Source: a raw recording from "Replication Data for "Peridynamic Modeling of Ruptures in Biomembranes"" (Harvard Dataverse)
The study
The authors combine experiments and computer simulation to study the mechanics of supported lipid membranes under tension. A multilamellar lipid vesicle placed on silicon oxide in buffer self-spreads as a flat double bilayer patch: a lower bilayer on the surface, an upper bilayer on top, with the vesicle as lipid reservoir. There are no cells.

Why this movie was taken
It is one of two deposited experimental recordings (October 2010 sample), made on different days with different laser lines and possibly different compositions, so they are not replicates. It was not selected for what it shows. Single panel, top view, one confocal plane, 40x/1.25 oil. Grey is the membrane label (Texas Red-DHPE according to the paper; 594 nm excitation); brightness is inferred to scale with the number of stacked bilayers, and bare surface is black. The file name suggests soybean polar lipid extract and 4 mM of a solute, probably calcium; both are unconfirmed. 0.369 µm/pixel, field about 189 µm. 255 frames, 1.668 s apart, 0 to 423.7 s, every second acquired frame. Time zero is the first deposited frame; time since vesicle deposition and temperature are unknown. No stimulus is recorded. Fixed contrast, no bleach correction or registration; the brightest spots saturate. Height is not resolved.

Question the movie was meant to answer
How do the outline of the membrane patch and the brightness within it change over time, if at all, and where?

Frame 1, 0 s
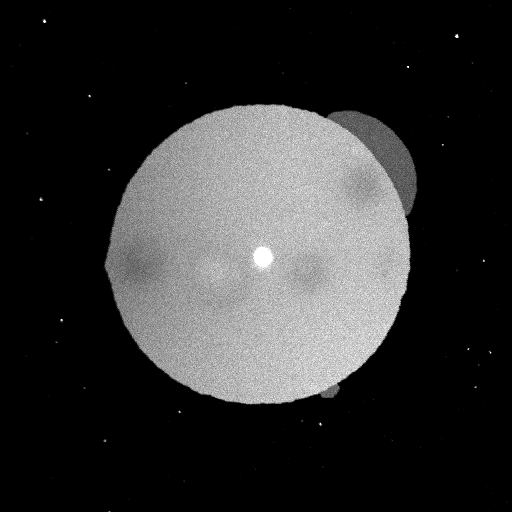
This is a cell-free lipid system in which a multilamellar vesicle feeds a flat double bilayer on silicon oxide. The lower bilayer adheres to the oxide, and the upper one lies over it, joined to it by a fold at the rim. In such patches, adhesion pulls the rim outward and lipid rolls around the fold from upper to lower bilayer, while the vesicle resupplies it. Adhesion pulling against friction and a limited supply puts the membrane under tension, and in other work the upper bilayer can eventually rupture. The recording asks whether the patch spreads, stalls or tears, and where.

At this moment the double bilayer is a nearly circular patch about 111 µm across, as expected if lipid spreads radially from one source. The saturated, roughly 8 µm spot near its centre is probably the vesicle. No sharp-edged, half-bright area marks a pore in the upper bilayer; the diffuse dim zones are more likely shading than missing membrane. A large lobe and a much smaller one project beyond the rim at about half the patch's brightness, consistent with single bilayer on the oxide. They may be adjoining patches met by the rim or lipid left by earlier rupture. One frame cannot show whether the rim is still advancing.

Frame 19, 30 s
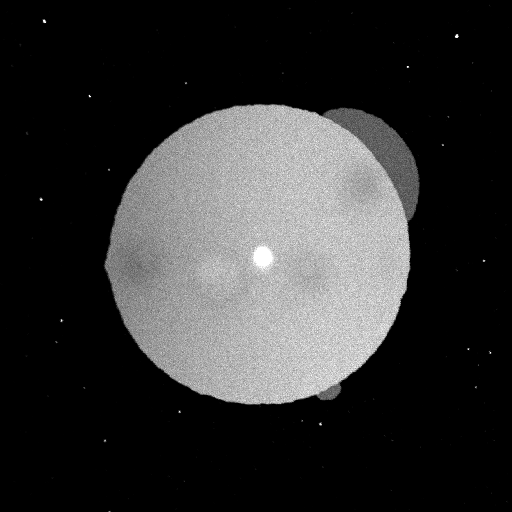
The double bilayer has stalled while single bilayer is still spreading from parts of its rim. Over 30 s, the round rim does not measurably advance or retract, but both dim lobes push onto bare oxide. The large lobe's front gains about 0.7 µm (0.02 µm/s), and its flanks gain about 2 µm where they meet the rim. The growth is gradual, with no jump.

The lobes therefore look like advancing adhesion fronts, which makes passive remnants of an earlier rupture less likely. The small lobe enlarges by far more than the few percent a bilayer can usually stretch, without obvious dimming, so lipid must be entering it. The double bilayer is the likely source, probably through local breaks in the rim fold, although growing neighbouring patches remain possible.

One guess is that the rim is held by pinning or exhausted supply; the vesicle spot looks unchanged. If the lobes do draw lipid from the patch, they should add to its tension, but no sharp-edged pore has opened and the interior shading remains diffuse.

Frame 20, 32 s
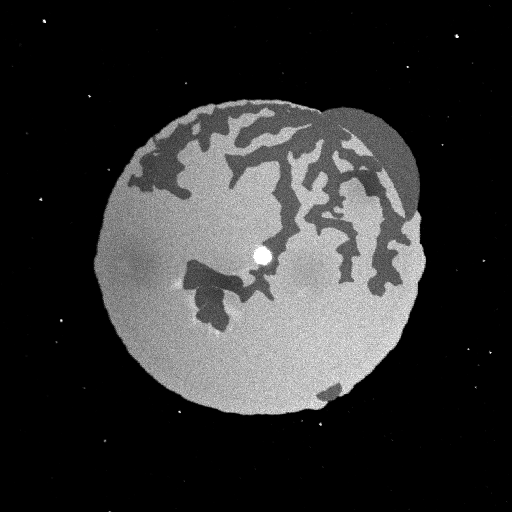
The upper bilayer has ruptured. Half-bright branches, matching the lobes' single bilayer, now cut through the patch, so the lower bilayer remains beneath them. They fan out from where the large lobe meets the rim, probably a weak, stressed site, though the first opening falls between frames. The farthest tips lie roughly 85-90 µm away, implying about 50 µm/s or more if they started there within this interval.

Rupture freed upper-bilayer lipid to roll around the fold, and the free rim jumped outward about 4-6 µm on the left, right and bottom. This favours tension from limited supply over simple rim pinning as the cause of the earlier stall. Beside the large lobe the rim hardly moved, and it advanced around the small lobe, as expected where single bilayer already covers the oxide.

In other work, such fractal pores are attributed to pinning between the bilayers, often by calcium bridges; here that is a guess.

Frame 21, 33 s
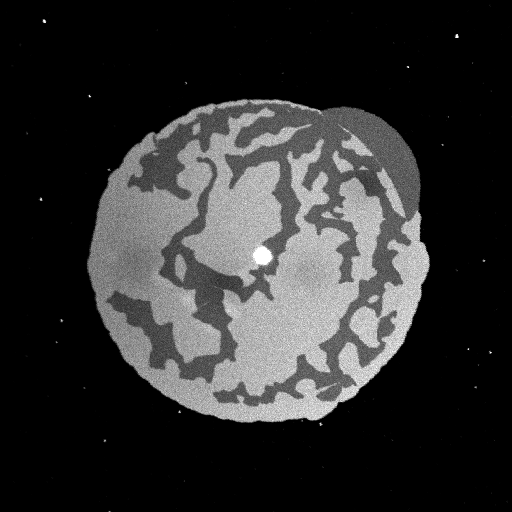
The rupture is still spreading through the upper bilayer, mainly by new branches invading intact membrane rather than by widening of the old ones. One arm, about 85 µm long, runs from the former right-hand tip past the small lobe and along the lower rim. A second, about 60 µm, curves from the torn area beside the vesicle toward the left rim. A third, also about 60 µm, winds between the vesicle and the upper-left tears, joining the two torn regions. These lengths imply about 35-50 µm/s if each grew from a single tip; the arm by the small lobe could instead have begun there.

Most older edges near the large lobe have barely moved, and upper-bilayer islands stay in place, which supports pinning to the lower bilayer; calcium remains a guess. The new openings probably release lipid toward the rim: it advances about 2.5-3 µm on the left and bottom and about 1-2 µm on the right, beside newly torn sectors. The upper rim, where the branches beneath it barely changed, stays still, suggesting locally spent tension or supply.

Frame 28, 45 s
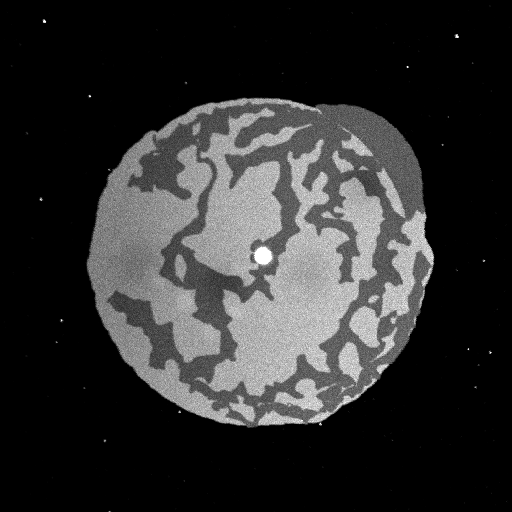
The rupture now proceeds in bursts: after a small extension near the lower left, the margin holds for about 7 s, then tears again between 42 and 43 s. In that single interval, a strip about 50 µm long opens just inside the right and lower-right rim, and a similar length of branches opens along the bottom. Beside them the rim jumps about 1-2 µm outward, while the left rim stays put, which supports rupture releasing lipid locally to the spreading edge.

Along part of the lower right, single bilayer now reaches bare oxide, so the upper bilayer and its fold have probably been used up there. Tension may rebuild at the rim until pinned membrane gives way; the inner islands scarcely move.

Two small pores also open abruptly against the vesicle, by 35 s and by 40 s. Together with the older tear they nearly ring it with single bilayer, leaving only narrow strands of upper bilayer, which probably weakens its supply link. The large lobe creeps forward about 0.6 µm, roughly 0.05 µm/s, faster than before rupture.

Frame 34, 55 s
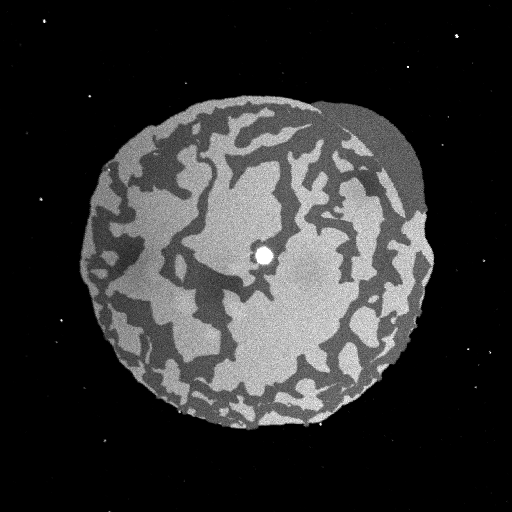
The upper bilayer has torn in another burst, this time in the left sector that the last one spared. It held for about 9 s, then between 52 and 53 s the old lower-left tear gained openings along roughly 80-90 µm of the left and lower-left margin. By 55 s the tear had climbed about 20 µm further toward the upper left, so this burst spans at least two steps, the second smaller.

The rim follows the tear. It jumps about 2-3 µm outward on the left, then advances about 1-2 µm at the upper left as the tear arrives, while the right rim stays still. This strengthens the idea that rupture releases lipid to the nearest spreading edge. The top rim, static earlier, also gains about 1 µm, so supply or tension there was not permanently spent.

Thin slivers of upper bilayer remain along the lower-left rim, and older inner edges stay put, consistent with pinning. The long pause followed by sudden failure suggests tension builds until pinned membrane gives way, though tension is not measured here.

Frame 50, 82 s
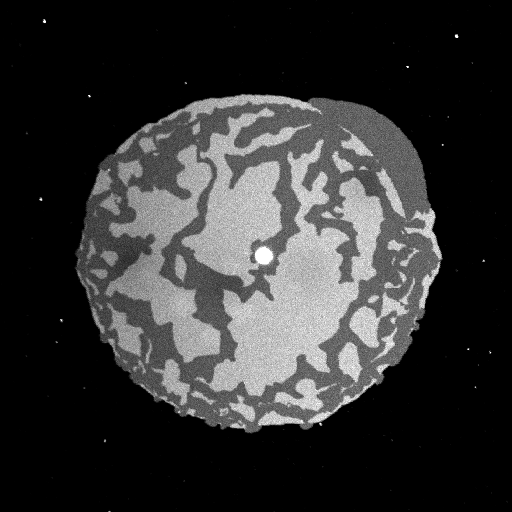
The upper bilayer keeps failing sector by sector around the patch's margin, and each failure releases lipid to the rim beside it. By 57 s the tear has broken up the upper-left margin, and by 63 s more of the left margin, where the rim moves out about 1 µm. Between 67 and 70 s the formerly intact right margin below the large lobe shatters in two steps, and its rim gains about 3 µm. After that little new tearing appears.

The inner islands around the vesicle hold their outlines throughout, so failure stays concentrated near the rim. Tension is probably highest there, with pinning shielding the interior.

Where tears have reached the lower rim, small single-bilayer bulges, a few micrometres wide, grow slowly onto bare oxide. They look like miniature versions of the original lobes, supporting the earlier idea that lobes begin at local breaks in the rim fold. The large lobe also creeps out about 0.6 µm, so adhesion is still drawing lipid outward between bursts.

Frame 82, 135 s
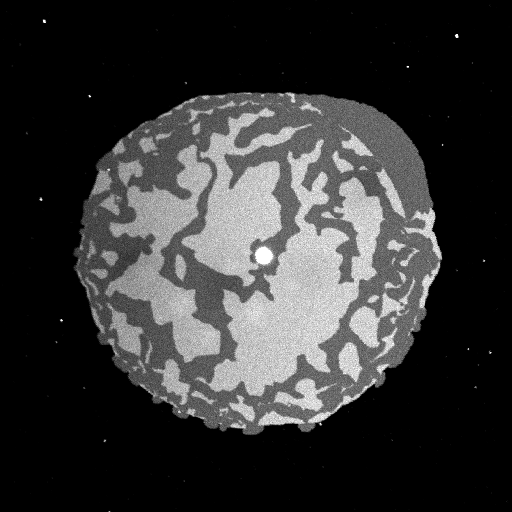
The last long stretch of intact upper bilayer at the rim has failed, after the longest pause so far. The double-bilayer band along the top margin holds until 125 s, about 55 s after the previous burst. Then, within a single interval between 125 and 127 s, it shatters over roughly 75 µm, leaving thin slivers, and changes little by 135 s. The adjoining rim jumps about 1.5-2 µm outward at the upper left and beside the large lobe, and about 1 µm at the crest, again matching upper-bilayer lipid released to the nearest edge. This band had therefore kept both lipid and enough tension to fail; pinning bonds yielding slowly under load could explain the delay, but that is a guess.

During the pause, single-bilayer bulges along the left, lower and right margins grow by up to about 1 µm, near 0.02 µm/s, and the large lobe's front gains about 0.6 µm. Adhesion probably still pulls, but the supply is dwindling as intact fold disappears. The inner islands and the vesicle spot do not change, consistent with strong pinning and little resupply.

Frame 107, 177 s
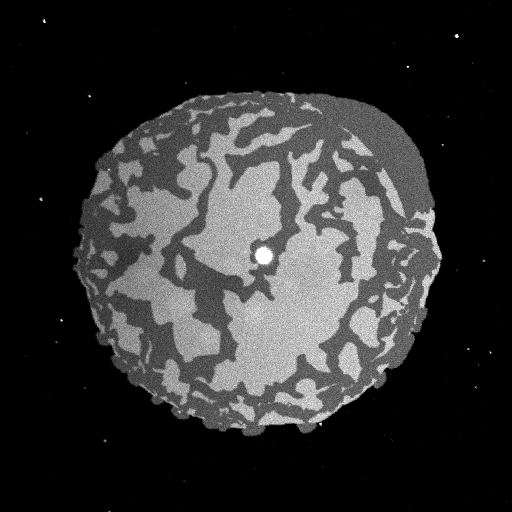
The upper bilayer has nearly stopped rupturing: for about 42 s no new burst appears, and even the narrow slivers near the rim largely keep their shapes. With the last long intact band gone, little connected upper bilayer probably remains at the rim to transmit tension, so the fragments sit pinned and relaxed. A slow rebuilding of tension before another failure remains possible.

Only slow adhesive spreading continues. Single-bilayer bulges along the left, lower and right margins gain about 0.5-1 µm, or 0.01-0.02 µm/s, while the large lobe barely moves. Small new bumps appear along the top crest, where the band shattered, further supporting bulges starting at breaks in the rim fold. Their lipid probably comes from remaining fold and slivers, or slight stretching of the lower bilayer.

The inner islands fade by about 8% without changing outline, but single bilayer fades equally, and both had brightened by a similar amount beforehand. Drifting illumination or focus therefore fits better than dye bleaching or lipid loss. The vesicle spot and neighbouring pores look unchanged, giving no sign of renewed supply.

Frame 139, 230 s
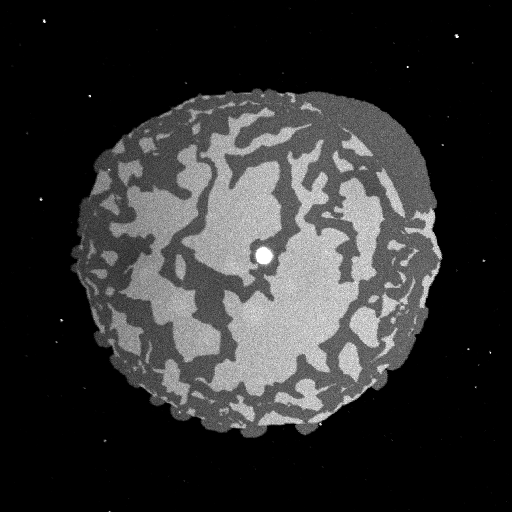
The upper bilayer has almost stopped failing, but one inner island left of the vesicle tears between 210 and 212 s. It loses roughly the outer 5-6 µm of its leftward point, leaving a tiny detached scrap, while its opposite edges stay put. A sliver near the right rim also opens a few tiny pores at 195-197 s. The note at 177 s probably overstated how relaxed these fragments were: some retain tension, and pinning bonds can still give way late.

No sharp local rim jump follows, but the patch's covered area grows about 34 µm² within 7 s, against about 13 µm² in quiet stretches. The excess equals roughly half the 42 µm² of membrane torn away, so part of the island's lipid seems to reach the lower bilayer and let it spread, mostly at the left and lower left. The route is not visible; places where the two bilayers are joined are a guess. A bright particle lay on the island around then, but whether it triggered the tear is unclear.

Single bilayer keeps creeping onto bare oxide. Bulges at the upper left, left, bottom and lower right gain about 0.5-1.5 µm, at 0.01-0.03 µm/s, while the large lobe advances about 0.4 µm. Adhesion is therefore still pulling, with the vesicle spot showing no visible change.

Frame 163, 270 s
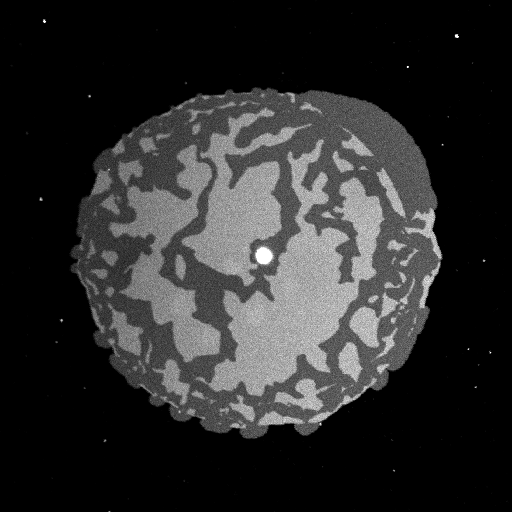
The upper bilayer is now essentially arrested: over 40 s no new tear or rim jump appears, and the island that tore at 210-212 s keeps its shape. That failure therefore looks isolated so far, not the start of a new series. The islands also keep their pointed corners and narrow necks. An open bilayer edge costs energy [PMC8188222], so a freely sliding fluid membrane would be expected to round up; the unchanged jagged outlines support strong pinning to the lower bilayer, though its chemistry remains unknown.

Only adhesion still does visible work. Single-bilayer bulges at the left, lower and lower-right margins and along the top crest gain at most about 0.5 µm, roughly 0.01 µm/s, while the large lobe barely moves. Friction and scarce lipid probably limit them. The islands dim by about 10%, unevenly, without shrinking; single bilayer dims by the same fraction, so the cause is bleaching, illumination or focus, not thinning of the upper bilayer. The vesicle spot looks unchanged, but saturation could hide modest lipid loss from the vesicle.

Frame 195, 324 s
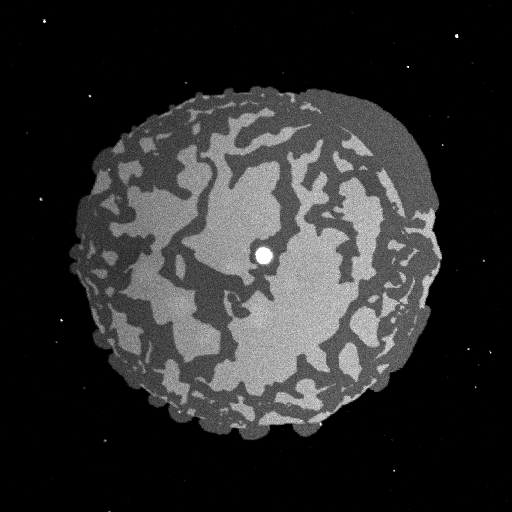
The upper bilayer has failed again after a long hold: the large island beside the vesicle tears at its vesicle-side left corner between 320 and 322 s, having kept its outline until then. The opening, roughly 8-10 µm long, forms just inside the island's edge and leaves thin, hooked strips along the old outline instead of pulling that edge back. The pinned border therefore held while membrane behind it gave way, as in the earlier rim failures that left slivers. A thin fragment near the right rim, just below the large lobe, also loses a few square micrometres at about 274 s.

The 270 s note called the system essentially arrested and the previous island tear isolated so far; this second island tear weakens both readings. Some islands probably keep residual tension, with pinning bonds yielding rarely and slowly, though light damage could also weaken them. The rim shows no local jump, but the covered area grows about 39 µm² in 7 s, three times the quiet rate, as small gains all around the outline. As after the 210 s tear, part of the freed lipid therefore seems to enter the lower bilayer and relax it widely; the route is unseen.

Single-bilayer bulges still creep outward by about 0.5-1 µm over the interval and the large lobe by about 0.4 µm, or 0.01-0.02 µm/s, so adhesive spreading continues. The vesicle spot gives no sign of renewed supply.

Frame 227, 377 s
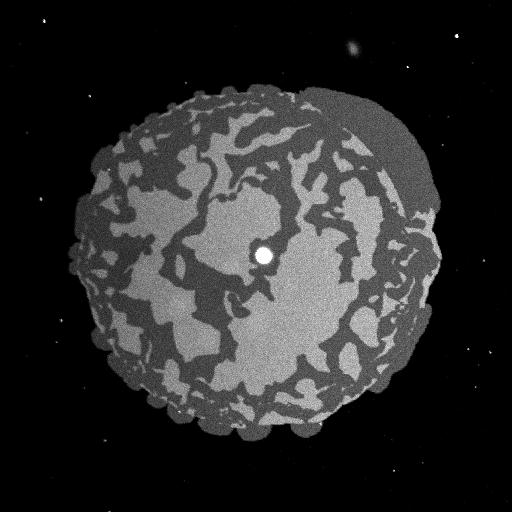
The upper bilayer keeps failing inside the patch: the island above and left of the vesicle tears in two main steps. Between 335 and 339 s a gap several micrometres long opens just inside its tip farthest from the vesicle. After a hold, between 354 and 357 s the tear extends past an old notch and across the neck, spanning roughly 30 µm and nearly or fully severing the island from the arms above. It then changes little.

Thin, hooked strips persist along the old edge, and the last stretch is a row of small pores, suggesting successive breaks between pinning sites. The notch probably concentrated stress. With three island tears since 320 s, "rarely" in the last note was too strong; slow bond failure or cumulative light damage could explain the clustering.

Each step is followed within about 2 s by faster spreading. After the larger one the covered area grows about 65 µm² in 7 s, against about 13 µm² in quiet stretches; many bulges gain 0.3-0.6 µm and one at the bottom about 1 µm. The excess is more than half the roughly 87 µm² torn, so lipid from inside the patch does reach the lower bilayer and ease its tension widely. The two bilayers may be joined at some pinning sites; in other work calcium makes charged vesicle membranes exchange lipid, often without full fusion [PMC13507246]. Over the whole interval most bulges creep about 0.5-1.3 µm outward and the large lobe about 0.5 µm, while the vesicle spot shows no visible change.

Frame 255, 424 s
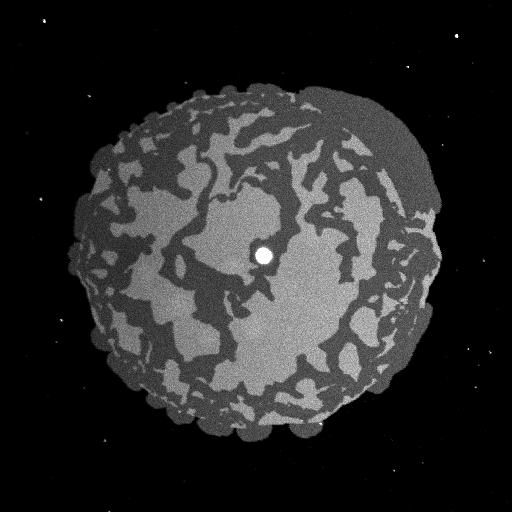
The upper bilayer holds through the last 47 s: no new burst or island tear appears, and the island severed by 357 s keeps its outline, including the row of small pores across its old neck. At most, the hooked strip left by the 320-322 s tear alters slightly at its base. About 65 s without a clear failure, under continued imaging, gives no support to steadily accelerating light damage, though so short a hold cannot exclude it. Earlier holds also ended in tears, so slow bond failure under residual tension remains possible.

Adhesion still draws single bilayer onto bare oxide. Bulges around the left, lower and top margins gain up to about 0.5-0.8 µm, roughly 0.01-0.02 µm/s, while the large lobe adds only about 0.2 µm; no sudden rim advance occurs. The vesicle spot shows no visible change, so resupply is not evident. The movie therefore ends with pinned upper-bilayer fragments on a continuous lower bilayer that is still spreading slowly, probably limited by friction and scarce lipid.

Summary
Adhesion to the oxide pulls the patch outward, and the upper bilayer pays for the new contact by giving up lipid to the lower one, probably mainly around the rim fold. At first the rim of the double bilayer was stalled, while single-bilayer lobes crept outward. Between 30 and 32 s the upper bilayer ruptured in branches fanning from the large lobe, and the free rim jumped 4-6 µm outward. Further bursts at 42-43, 52-57, 62-70 and 125-127 s shattered the margin sector by sector, usually with a 1-3 µm advance of the nearby rim. Between and after bursts, single-bilayer bulges crept outward at roughly 0.01-0.03 µm/s. Inner islands mostly kept their outlines but tore at 210-212, 320-322, 335-339 and 354-357 s; each tear was followed by a brief, widely spread quickening of the patch's growth. Tension limited by lipid supply and strong pinning between the bilayers explain this best, but neither was measured. No renewed supply from the vesicle was evident.

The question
The movie answers it clearly for one patch. The outline is nearly round, about 111 µm across (116 µm with the large lobe), at 0 s, and its double-bilayer rim does not move until 30 s. Overall width then grows in local jumps to about 127 µm at 33 s and 136 µm at 135 s, and the patch ends scalloped, about 138 µm wide, at 424 s. Inside, brightness falls in sharp-edged areas to about half, the lobe level, which fits loss of the upper bilayer above an intact lower one: branching through the interior at 33 s, throughout the margin by 135 s, and in islands by 424 s. Surviving double and single bilayer brighten and dim almost in proportion, so those changes reflect illumination, focus and late bleaching, not thinning. Causes and vesicle supply are answered only partly, because tension and height are unresolved and the vesicle spot saturates.

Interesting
First, the lipid budget nearly closes without the vesicle. Covered area grows about 38%, from 10,300 to 14,200 µm², while double-bilayer area falls about 39%, from 9,600 to 5,900 µm²; their sum stays within about 2%. From 40 s the vesicle is also ringed by single bilayer except for narrow strands, so it may be nearly cut off. Confidence is moderate, since thin slivers are near the resolution limit; imaging the vesicle unsaturated in 3D would test it.

Second, slow single-bilayer bulges appear where the rim fold has broken, while the right rim, which keeps a strip of double bilayer, does not measurably advance after 70 s. The intact fold may hold back single-bilayer spreading. Confidence is moderate; cutting the fold locally with a laser or micropipette should start a bulge.

Third, islands well inside the rim tear minutes later, just inside edges that mostly stay put, and covered area then grows by 29-65 µm² in 7 s instead of about 13 µm². The excess is roughly half of the torn area or more, so lipid from inside the patch apparently reaches the lower bilayer, perhaps where the bilayers are joined. This suggests residual tension and slowly yielding pinning bonds, with calcium only a candidate. Confidence is moderate for pinning and for the lipid transfer, low for its route and the trigger. Chelating calcium should let edges slide and round, varying light dose would test photodamage, and bleaching the dye in one island before it tears would show where its lipid goes.

